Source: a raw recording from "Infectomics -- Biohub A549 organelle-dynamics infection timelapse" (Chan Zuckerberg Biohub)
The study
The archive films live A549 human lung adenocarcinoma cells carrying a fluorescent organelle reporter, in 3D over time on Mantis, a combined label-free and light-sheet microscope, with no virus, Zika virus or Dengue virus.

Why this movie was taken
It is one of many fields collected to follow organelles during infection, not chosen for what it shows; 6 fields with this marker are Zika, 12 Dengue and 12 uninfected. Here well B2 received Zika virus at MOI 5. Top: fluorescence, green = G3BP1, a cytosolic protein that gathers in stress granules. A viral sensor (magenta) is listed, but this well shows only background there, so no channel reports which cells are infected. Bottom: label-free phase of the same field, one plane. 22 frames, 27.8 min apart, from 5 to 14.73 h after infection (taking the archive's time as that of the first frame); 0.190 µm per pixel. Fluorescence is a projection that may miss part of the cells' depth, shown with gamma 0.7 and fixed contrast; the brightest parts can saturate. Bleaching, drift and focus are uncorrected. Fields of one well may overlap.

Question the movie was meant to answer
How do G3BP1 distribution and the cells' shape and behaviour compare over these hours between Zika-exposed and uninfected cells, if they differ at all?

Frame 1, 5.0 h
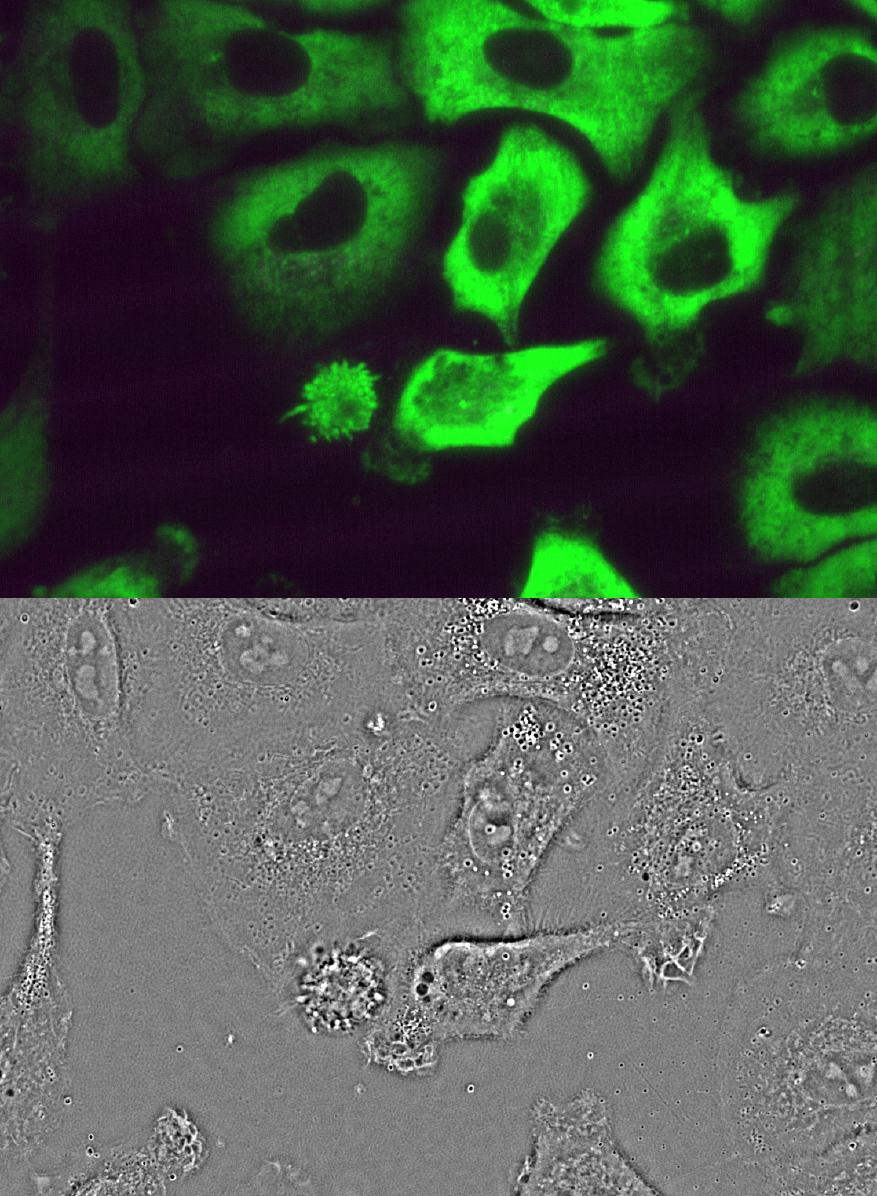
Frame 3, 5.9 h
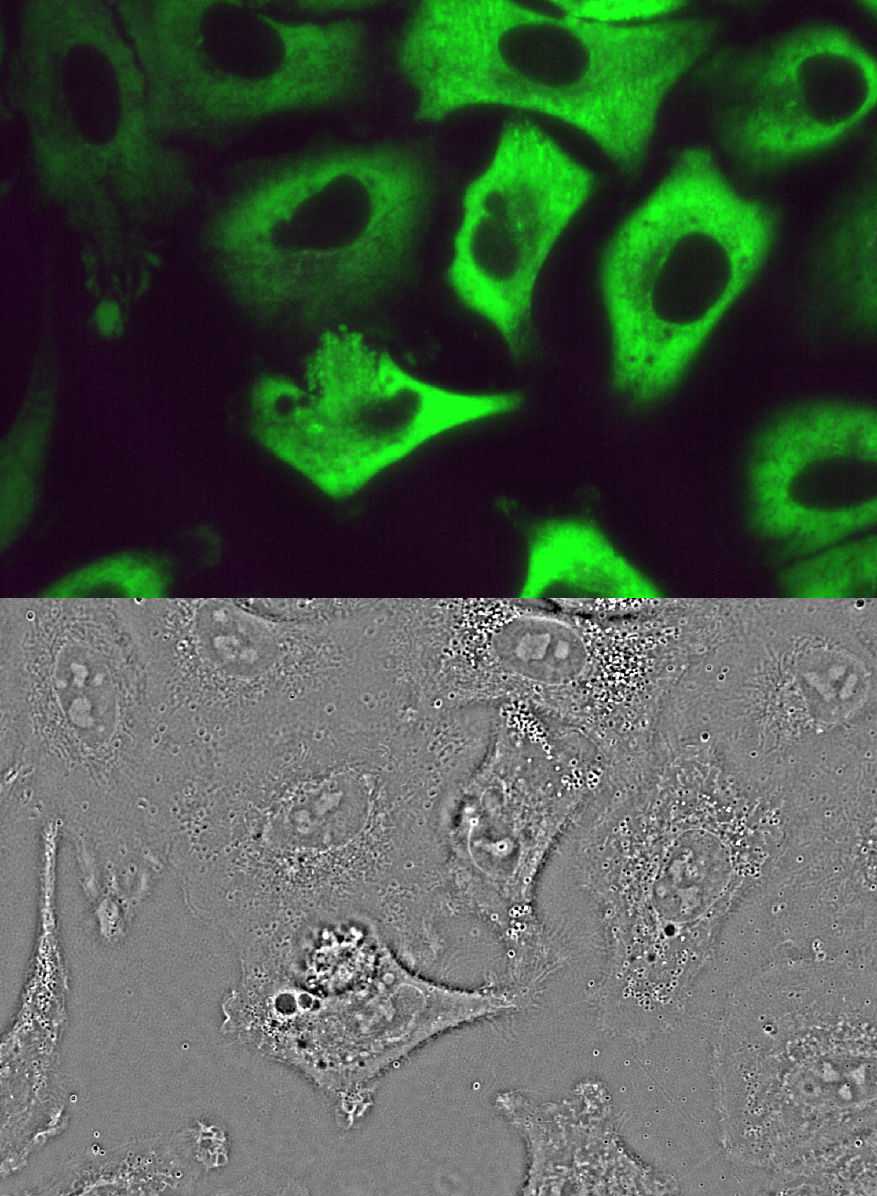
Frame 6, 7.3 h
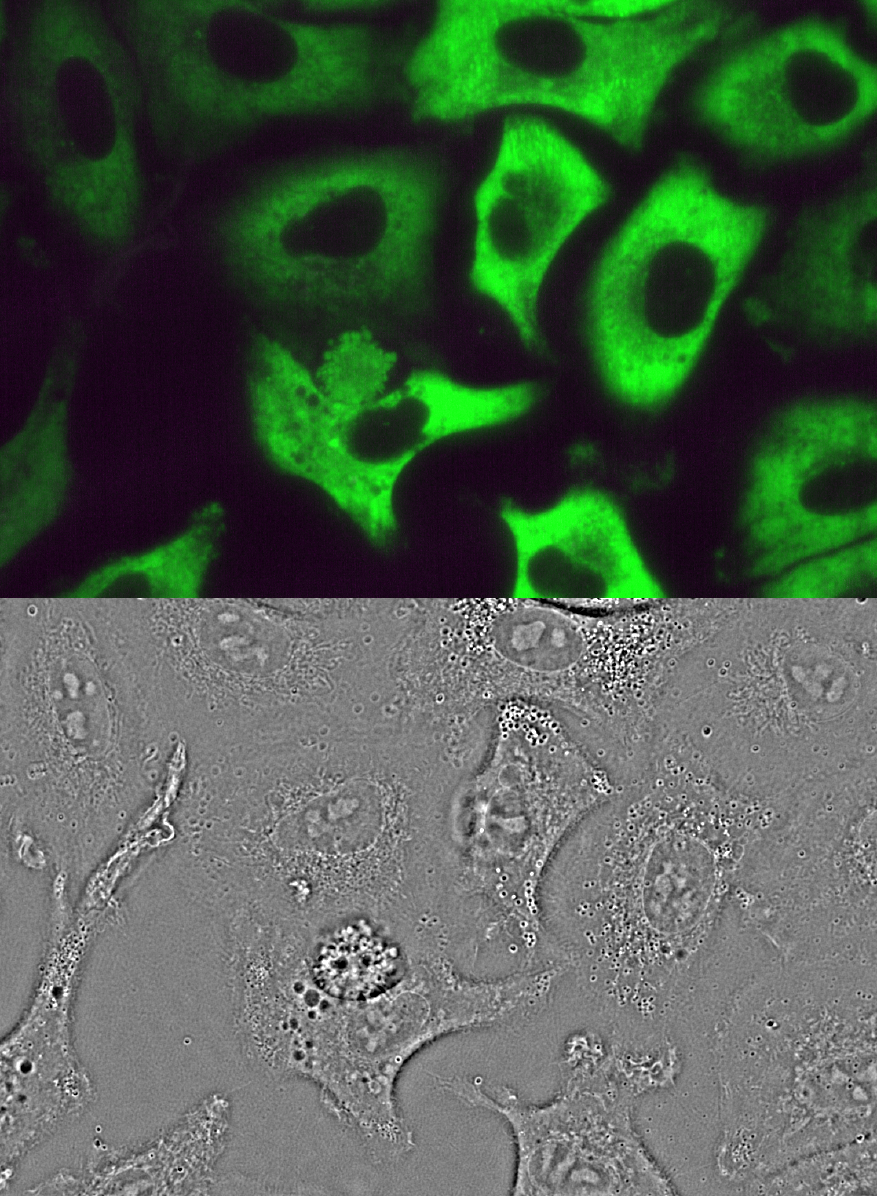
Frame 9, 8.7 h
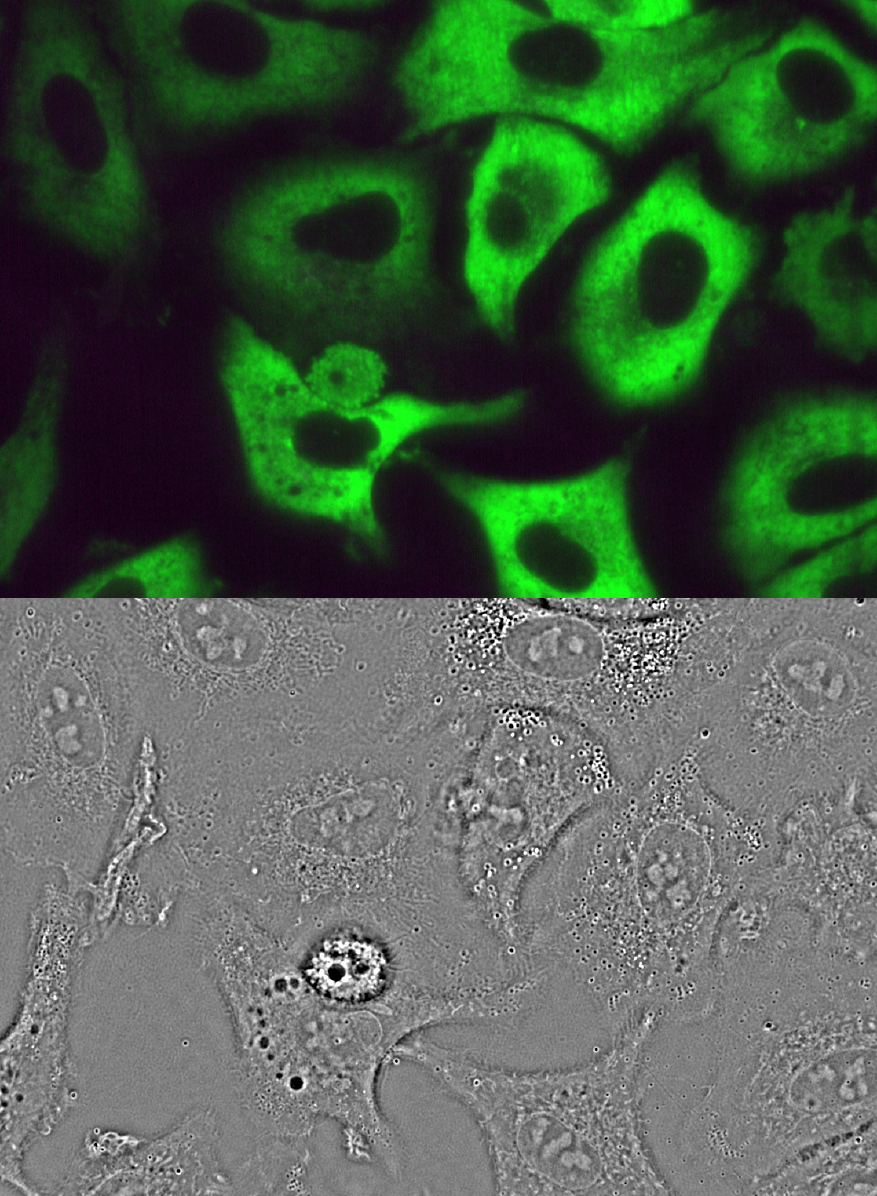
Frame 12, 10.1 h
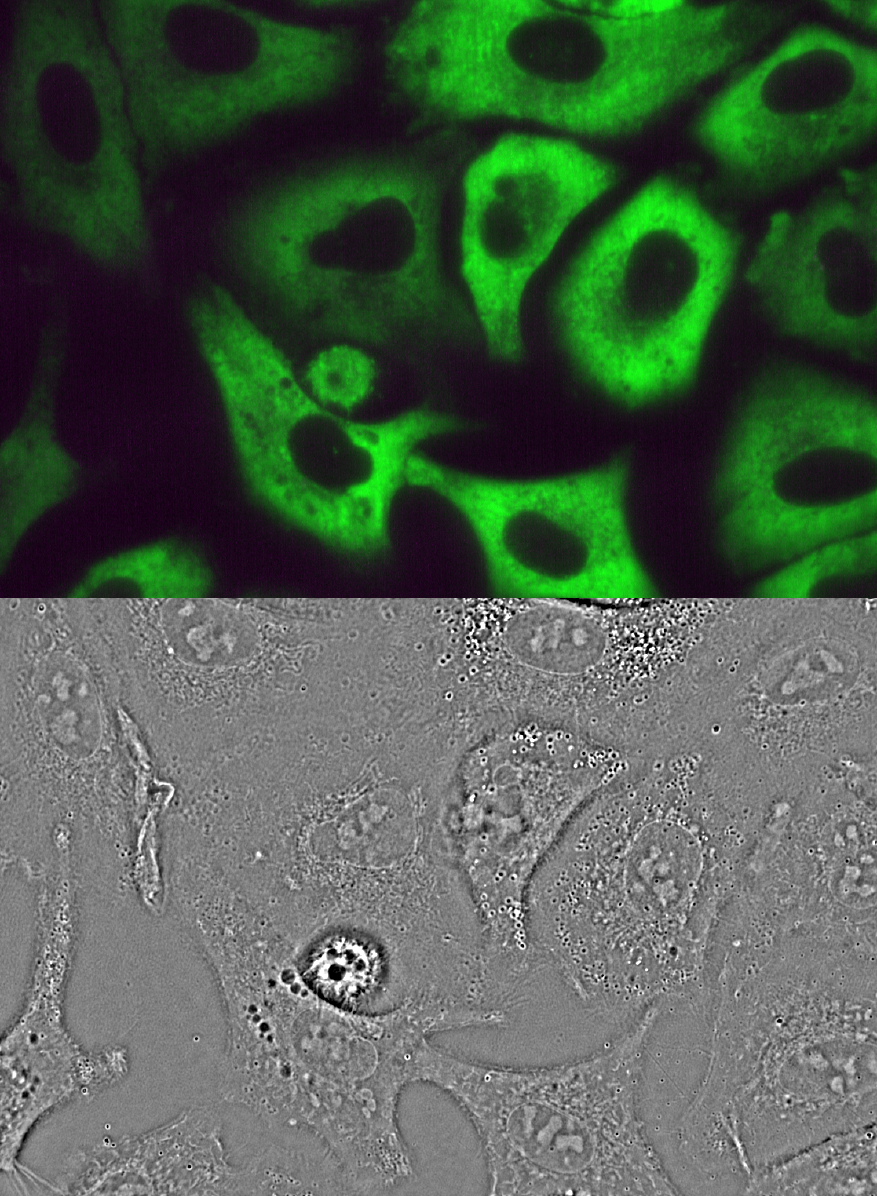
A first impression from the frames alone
Rounded, apparently nucleus-free G3BP1 body remodels for almost 10 h without lysing. Every spread cell shows a large G3BP1-free nucleus, but the round body is filled with G3BP1 at 5.0-7.3 h. A small G3BP1-poor hole appears only around 7.8-8.7 h, and phase shows several vacuoles by then. Knob-like blebs become short spikes by about 10-11.5 h, the body shrinks, and it ends as a ring. Its G3BP1 looks dimmest near 6.9 h and brighter once it has shrunk, as expected if a retained protein is concentrated by volume loss. A typical apoptotic cell would be expected to fragment or become permeable over a similar time (established knowledge). An anucleate cytoplast, a slow non-lytic death, or a cell whose nucleus is condensed or out of the projected depth are my guesses.

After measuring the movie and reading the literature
Small blebbing body shrinks but persists ten hours
One small round blebbing body in a Zika-exposed dish shrank, gained vacuoles and still held fluorescent protein after almost ten hours, but whether it was dying or lacked a nucleus was not tested, and its brief dimming was an illumination shadow.

What is untested comes first. No DNA, death or permeability marker and no 3D stack was available, so neither death, membrane integrity nor the absence of a nucleus could be tested. Everything below concerns one body.

It is real: seen in 22 of 22 frames, in both fluorescence and phase. It starts about 14 um wide with knob-like blebs, smooths, grows thin spikes and contracts to about 9 um by 12.9 h, with a rebound to 10.7 um at the end. It still holds G3BP1 well above background at 14.7 h, so complete bursting was not seen.

The reported dimming at 6.9 h is an artefact: in that frame a vertical dark column halves the body and the cells above and below it, but not material to either side. Without it, intensity shows no trend with time (rho -0.04, p 0.85) or diameter (rho -0.26, p 0.26). Frames 8-18 alone do rise, 101 to 136, as the body shrinks, but then fall to 100. A sphere keeping all its protein should rise about threefold (inference). Concentration is not established and partial loss is not excluded.

The late hole and final ring fit a vacuole. The dimmest point lies within 1 um of the darkest phase vacuole in 10 of 16 frames from 7.8 h on; in 4 frames the distance is larger and compatible with chance, and in 2 no hole is visible.

No nucleus-sized void appears: at most 2.84 um, against 7.3-14.9 um for control nuclei, found in 5 of 6 cell-frames. The projection's limited depth could produce this. The adjacent cell's nuclear region looks filled in frame 1 and empty in frame 2, and an uninfected thick cell has a partly filled nucleus. Dividing cells are also G3BP1-filled but resolve quickly.

The best reading, inferred at about 60%, is a slow-dying rounded cell or large fragment. The nearest paper opened shows spikes, blebs and contraction in apoptotic HeLa cells over 3 h, with spikes first. What is left is a longer course in one A549 body. A true cytoplast is about 20% likely.

A second persistent vacuolating body, which does not shrink, was seen in 1 of 5 other movies, from the same well; none was seen by eye in two uninfected, one Dengue and one further Zika field. This cannot implicate Zika; published A549 killing is much later. The dataset has no paper.

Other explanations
1. Anucleate cytoplast or large cytoplasmic fragment, about 20%. For: no void above 2.84 um in 22 of 22 frames and small size. Against: hidden nuclei do occur in these data; no parent or separation was filmed. Missing test: 3D nucleus. 
2. Live rounded or poorly attached cell, about 12%. For: active surface, retained reporter, late size rebound. Against: never respreads in 9.7 h, gains vacuoles. 
3. Mitotic or arrested cell, about 5%. For: dividing cells here are G3BP1-filled and can bleb. Against: those resolve within a few frames; this body shrinks for hours. 
4. Zika-driven vacuolating death, about 3% as a distinct cause: infection is unreported and 5 h is early; the A549 study opened reports death over days and cites 48 h at high MOI. 
5. Imaging artefact: accounts for the 6.9 h dimming, not for the body, which is seen in both phase and fluorescence.

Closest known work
Nearest opened: PMC12384366, time-lapse of HeLa cells after doxorubicin. Same: surface spikes, blebs, progressive contraction. Differs: drug-induced, 3 h, spikes before blebs, no G3BP1. Left as new: only the 9.7 h course of one A549 body with a cytosolic reporter. 
PMC12401683 (opened): apoptotic bodies then rupture, cited as stable about 3-6 h in culture; differs: macrophages, isolated bodies, BH3 mimetics. 
PMC7349056 (opened): ZIKV-infected A549 lacking RIG-I shrink and bleb, wild type largely protected; differs: days, population assays. 
PMC10329692 (not opened, abstract): neuronal cells can recover from profound blebbing; differs: ethanol, recovery. 
PMC12341899 (not opened): enucleated cells move; lead for the cytoplast rival. 
PMC9555206 (not opened): ZIKV-induced vacuoles in neural progenitors; lead only.

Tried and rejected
Concentration by volume loss: not established; the dim point is a shadow and there is no trend once it is removed, although frames 8-18 alone rise with shrinkage. Hole as a shrunken nucleus: disfavoured by the match to a phase-dark vacuole in 10 of 16 frames, with 6 of 16 not matching within 1 um. Integrated signal as protein content: not valid in a limited-depth projection. Phase-texture detector for counting bodies: flagged ordinary cells and output was truncated, so not used; absence elsewhere is by eye.

